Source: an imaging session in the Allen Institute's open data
# A motor cortex neuron that answers the start of a trial almost only after a success

For sixteen minutes, one neuron in a mouse's motor cortex controlled the animal's access to water. Each trial began with the water spout withdrawing and a tone sounding, and the best thing the neuron could do was to fire at once. It did so on 21 of the 39 trials that followed a reward, and on just 1 of the 35 that followed a failure. Later in the trial it fired at about the same rate whatever had happened before.

The neuron thus seems to have had two ways into a burst. One was fast and tied to the aftermath of success, and the other came at no fixed time. The bursts themselves were not new: they belonged to a group event that this patch of cortex had produced at least once at rest. What varied through the session was when and how often that event occurred, while its size in the controlling neuron showed no trend.

## The circuit and the task

Layer 2/3 of primary motor cortex is a network of interconnected excitatory neurons that combines sensory and motor input and passes it to the output neurons below. A brain-computer interface makes one of these cells the thing that is rewarded. In the published account of this task, mice raised the activity of the chosen cell within tens of trials while most other cells changed little (Daie and colleagues, 2026, bioRxiv preprint).

Here, 23 hand-picked cells were followed about 125 µm deep in a year-old, head-fixed female mouse. Her excitatory neurons made the calcium indicator GCaMP6s, which brightens when a cell fires. Activity is given as the percentage rise above resting brightness.

One cell, the conditioned neuron, drove a motorised water spout. Each trial waited until this neuron was quiet. The spout was then pulled back, and a tone followed 0.18 s later. Whenever the neuron's brightness exceeded a threshold, the spout stepped closer. Eleven steps, about 6 mm, brought it into the zone where a lick released water. The neuron had ten seconds to do this and succeeded on 39 of 75 trials. About five minutes of usable recording came from rest periods beforehand.

This session had one unusual ingredient. After every trial, a pulse of blue light lasting 0.9 to 2.7 s interrupted imaging, ending about 2.2 s before the next tone. Its purpose is not recorded, and I return to it at the end.

## 1. A nearly silent cell burst about nine times more often in the task

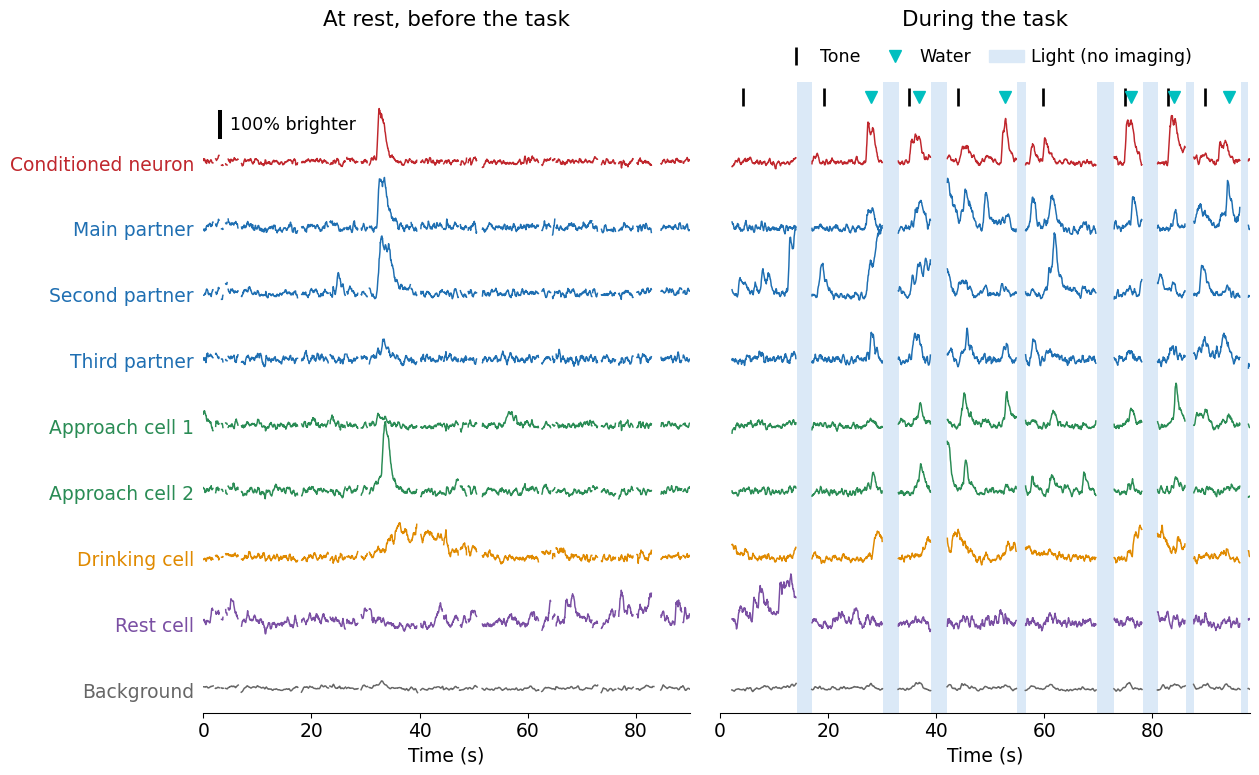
At rest the conditioned neuron produced only three bursts, or roughly 0.6 per minute. A burst here is a rise of more than 55% that stays elevated for at least 0.4 s. During the task it produced 67, or 5.4 per minute. The figure shows one resting burst and a successful stretch of the task, together with some of the neighbours described below.

A typical burst peaked at 119% above rest and lasted 2.2 s, part of which is the indicator's slow decay. Bursts occupied about a fifth of the recorded time but delivered 93% of the spout's steps on successful trials. The spout arrived a median of 1.2 s after a burst began. Of the 36 failed trials, 24 contained no burst at all. Bursts that came in time to count but did not finish the job were smaller than those that did, 86% against 144%.

The higher rate was there from the start of imaging, which followed six unimaged, unrewarded trials. The neuron burst 5.7 times per minute over the first 28 imaged trials. Nor was it alone, since 14 of the other 22 cells at least doubled their event rates. The rise is therefore probably a change of state, from sitting quietly to working for water. It may draw on earlier training, about which this recording says nothing.

## 2. The burst belongs to a loose group that existed before the task

When the conditioned neuron burst, nearly the whole field brightened a little. Even the quietest cells rose by about 11%, probably because the surrounding mesh of axons and dendrites contributes light to every cell. This background explains about half of the apparent agreement between cells: without it, the median correlation between pairs falls from 0.18 to 0.08.

Seven of the other 22 cells still rose clearly with the bursts beyond this background, by more than chance timing could explain. Five of them, which I call partners, rose within about 0.4 s of the conditioned neuron. They gained roughly 10–40% in the first second, against its 80%, and they took part even when no water followed. The other two came later and are described in finding 5.

The group was loose. Each of the seven joined between 25% and 64% of bursts, and a typical burst recruited three of them. Their response sizes varied almost independently from burst to burst (mean correlation 0.13). Yet the overall arrangement was steady. The pattern of recruitment across cells in the first 28 trials matched that in the remainder with a correlation of 0.79.

The pattern also preceded the task. The resting burst in the figure, about eight minutes before the first imaged trial, matched the average task pattern with a correlation of 0.83, leaving out the conditioned neuron itself. No other part of that rest period matched as well. A second resting burst matched less well, at 0.33, and the third came too near the start of a recording to judge. For comparison, single bursts during the task had a median match of 0.46.

The likeliest mechanism is a shared input that reaches all these cells, perhaps accompanying a movement, with each cell crossing its firing threshold only some of the time. On this reading the mouse earned water by calling up an event already in her repertoire. The evidence from rest amounts to only two events, however.

## 3. The start of a trial triggered a burst almost only after a reward

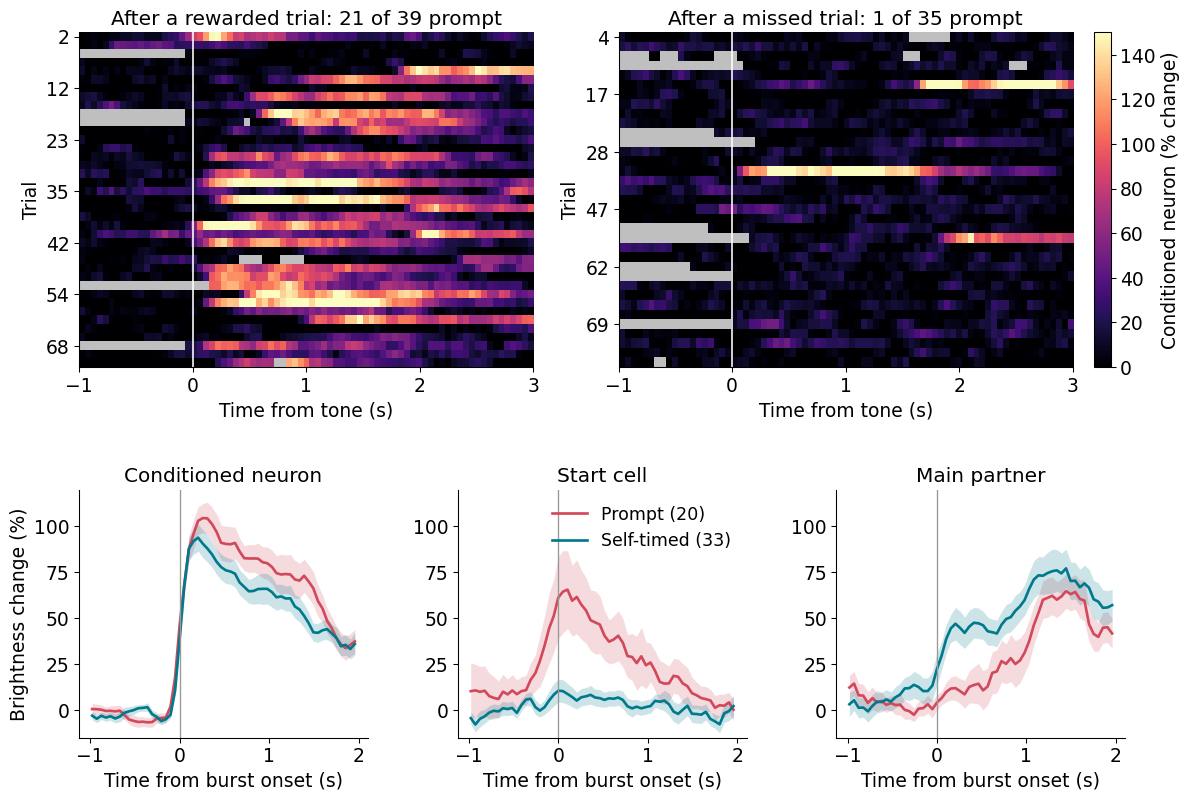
The upper panels show the conditioned neuron on each trial, split by the outcome of the trial before; grey marks missing data. Call a burst prompt if it began between the spout's withdrawal and one second after the tone. Prompt bursts occurred on 54% of trials after a reward and 3% after a miss (p < 0.00001). Their median onset was 0.17 s after the tone. They were useful: 16 of the 22 trials with a prompt burst succeeded, in a median of 1.8 s, whereas 23 of the other 53 succeeded, in 5.5 s.

A simple explanation would be that the mouse had long alert spells, in which rewards and bursts both clustered. Two observations argue against this. The effect held within blocks of eight neighbouring trials. It was also confined to the opening second. After that, the neuron burst 5.1 times per minute following a reward and 3.7 following a miss, a difference within chance. Nor were prompt bursts simply the tail of drinking, since the last detected lick usually lay two or more seconds in the past.

The tone alone was evidently not enough, because it was the same on every trial. My best guess is that the trigger was the spout leaving. After a reward it sits at the mouth, and its sudden withdrawal should be a strong stimulus to the whiskers and face. Touch input to motor cortex, or a movement made in response, could then ignite the burst. The earliest prompt burst was already under way as the tone began.

Distance travelled cannot be the whole story, though. On 12 missed trials the spout had come more than halfway, and only one of these was followed by a prompt burst. Either the spout must be very near, or a recent reward makes the circuit more responsive to the start of a trial. This session cannot separate the two. In either case, a success that followed a reward came faster, although success was not reliably more likely (59% after a reward and 43% after a miss, p = 0.24).

## 4. Prompt and self-timed bursts arose in different surroundings

The conditioned neuron's prompt bursts were about the same size as the self-timed ones that arose later in a trial, with peaks of 120% and 130%. Two neighbours, singled out after the fact, treated them differently, as the lower panels above show (means and standard errors, background removed).

One cell outside the group of seven, the start cell, rose on average by 41% in the first 0.7 s of prompt bursts and by 7% in self-timed ones. Five large responses carried much of that average, and the cell did little in about half of prompt bursts. When it fired strongly, it led the conditioned neuron by about 0.1 s. The main partner leaned the other way. It joined the onset of 21 of 33 self-timed bursts but only 2 of 20 prompt ones, though it caught up about a second later.

Together, the 22 neighbours identified the type of a held-out burst with 82% accuracy, where chance is 50%. Much of that difference was in place beforehand, however. Their activity about a second before the burst already gave 70–75%, whereas the change at its onset gave only about 60%. One cell, for instance, stood 32% above rest just before trials that followed a reward, and 11% before those that followed a miss. Daie and colleagues likewise saw activity persist from a reward until the next trial.

The two kinds of burst may therefore be much the same event, launched from different states of the circuit. The start cell could help to set off the fast kind, but firing first does not show a connection, and the conditioned neuron often managed without it.

## 5. Other cells took over as the spout arrived and the mouse drank

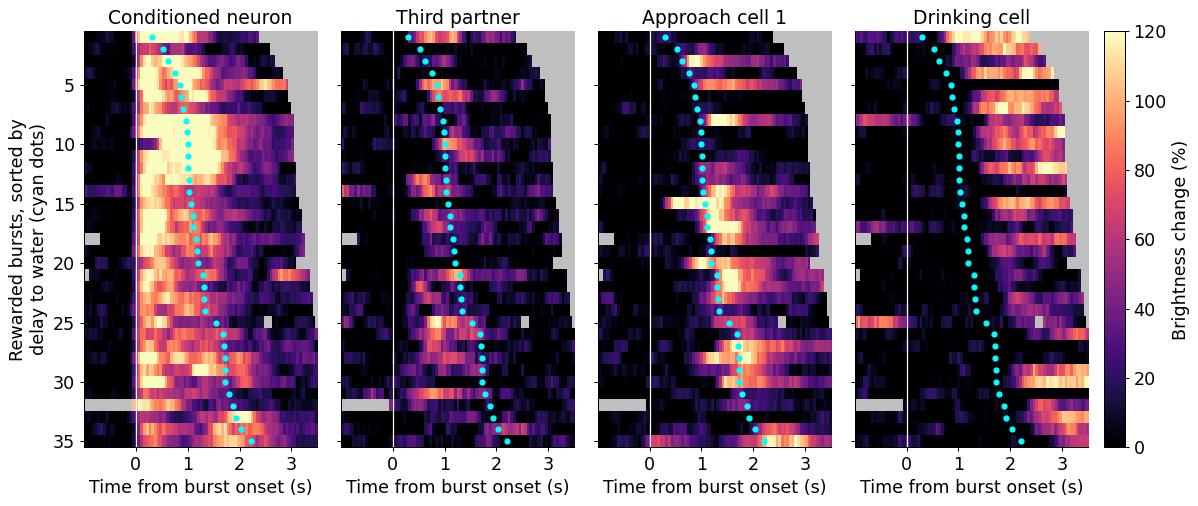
Averaged over trials, the cells seem to fire in a sequence lasting about two seconds. The delay between burst and water varied, however, and this shows that the sequence has two anchors. In the figure, the third partner keeps its place about half a second after the burst begins, wherever the water falls. On held-out trials, burst timing explained 16% of its variance and reward timing only 4%.

The two late members of the group, the approach cells, rose as the spout closed in. They reached half their peak 0.1 and 0.2 s before the rewarded lick, so they cannot simply be responding to water. They rose by 45% and 76% after rewarded bursts, and by 9% and 26% after unrewarded ones. The first clearly tracked the spout's arrival: reward timing explained 31% of its variance and burst timing 18%. The second was erratic, and either anchor explained only about 10%.

A further cell, the drinking cell, reached half its peak 0.5 s after the water and stayed active until the light interrupted imaging. It responded to 28 of the 39 rewards, and on average not at all to unrewarded bursts.

Much of this sequence is therefore probably strung together through the outside world. The burst moves the spout, the nearing spout prompts touch and the first lick, and drinking follows. The names describe timing only. The second approach cell also fired in the resting burst, and the drinking cell then stayed active for about ten seconds with no task running. That favours the idea that both cells follow mouth or face movements rather than reward itself.

## 6. One cell fired mainly in the lulls

The rest cell produced 8 to 9 events per minute before the task and 2.7 during it. The rig had at first been set to read this cell, so it may have been picked for being busy at rest. Within the task, it was active for 8% of the time between bursts but only 0.3% of the time during them. Background light cannot explain this, because the background rises during bursts and would push the other way.

Its silence began well before the bursts, however. It was active for under 3% of the four seconds leading up to one, against 13% of the time when no burst lay within four seconds. Within single trials, its avoidance of the burst itself was not clearly beyond chance (p = 0.07). The two cells therefore probably follow a slow change of state in opposite directions, perhaps between stillness and effort. Local inhibition could contribute, but inhibitory cells were not recorded.

## 7. Activity rose without bursts growing, and then fell away

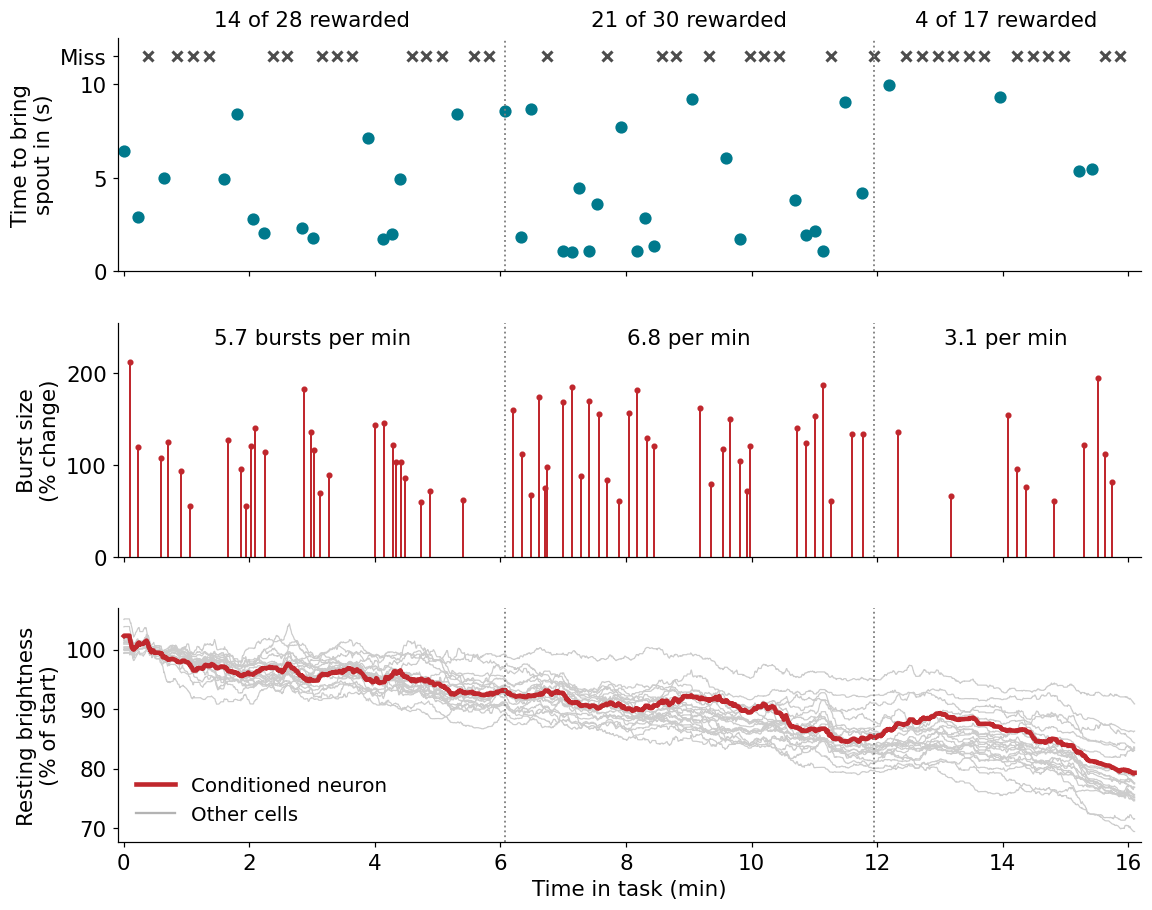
In the published task, the conditioned neuron's average activity roughly doubles by the fortieth trial. This neuron did something similar, though unevenly. Its average activity within a trial went from 22% in the first six minutes to 50% in the next six, partly because earlier bursts made trials shorter; over all recorded time it went from 15% to 24%. Burst size showed no trend across the session (rank correlation 0.05). Success went from 14 of 28 trials to 21 of 30, a gain within chance (p = 0.18). I drew these divisions after seeing the data, so comparisons between them are descriptive.

The best hint of learning lies in timing. Very fast bursts, beginning within 0.3 s of the tone, followed 1 of 14 rewards in the first period and 12 of 25 thereafter. Against this, the one early example came on the second trial, and latency showed no significant steady decline. The fast route may have been strengthened, but it was available from the start.

In the last four minutes, only 4 of 17 trials succeeded. Part of the reason was optical. The conditioned neuron's resting brightness fell by 19% over the session, much like that of the other cells. The original threshold, at first 36% above rest, therefore ended up 68% above it. The experimenter lowered it for the last few trials.

Dimming was not the main reason, however. Replaying the neuron's activity with its brightness restored rescues at most three of the 13 late failures. Ten of them contained no burst, even when judged against the cell's dimmed baseline. The burst rate had fallen from 6.8 to 3.1 per minute.

Waning thirst is one possible cause. Licks per rewarded trial fell from 32 to 23 between the first and last thirds of the rewards, but most of that fall preceded the slump, and the mouse still licked within about 0.1 s whenever the spout arrived late in the session. The dependence on success could have deepened the slump, since a miss was almost never followed by a prompt burst.

## What remains open

The bursts may well accompany a body movement, and no video was available to check. The brain shifted sideways by about 1 µm during bursts, against 0.5 µm at other times, but the difference was not reliable without licking. The shift is unlikely to have produced the signal itself. Bursts were just as large when the brain was nearly still, and they were unrelated to changes in focal depth. Cell positions were unavailable, so whether partners lie close together is unknown.

The blue light is the other unknown. Sixteen similar interruptions before the task left no clear after-effect on the conditioned neuron. During the task, pulse length scaled with the previous trial's length, which kept the light on for about 16% of the time. This resembles a schedule used elsewhere to drive a light-activated blocker of the plasticity enzyme CaMKII (Widmer, O'Toole and Keller, 2022, eLife). The mouse had received two brain injections, but their contents are not listed, so any link is a guess. With no light-free trials for comparison, the light's effect is unknown, and this session should not be assumed to show unperturbed learning.

What this one mouse does show is that a neuron's apparent response to a cue can depend almost entirely on how the previous trial ended, whether through the reward or through where it left the spout. An average over trials would have shown a modest response to the tone, and it would have grown whenever the animal happened to succeed more often.

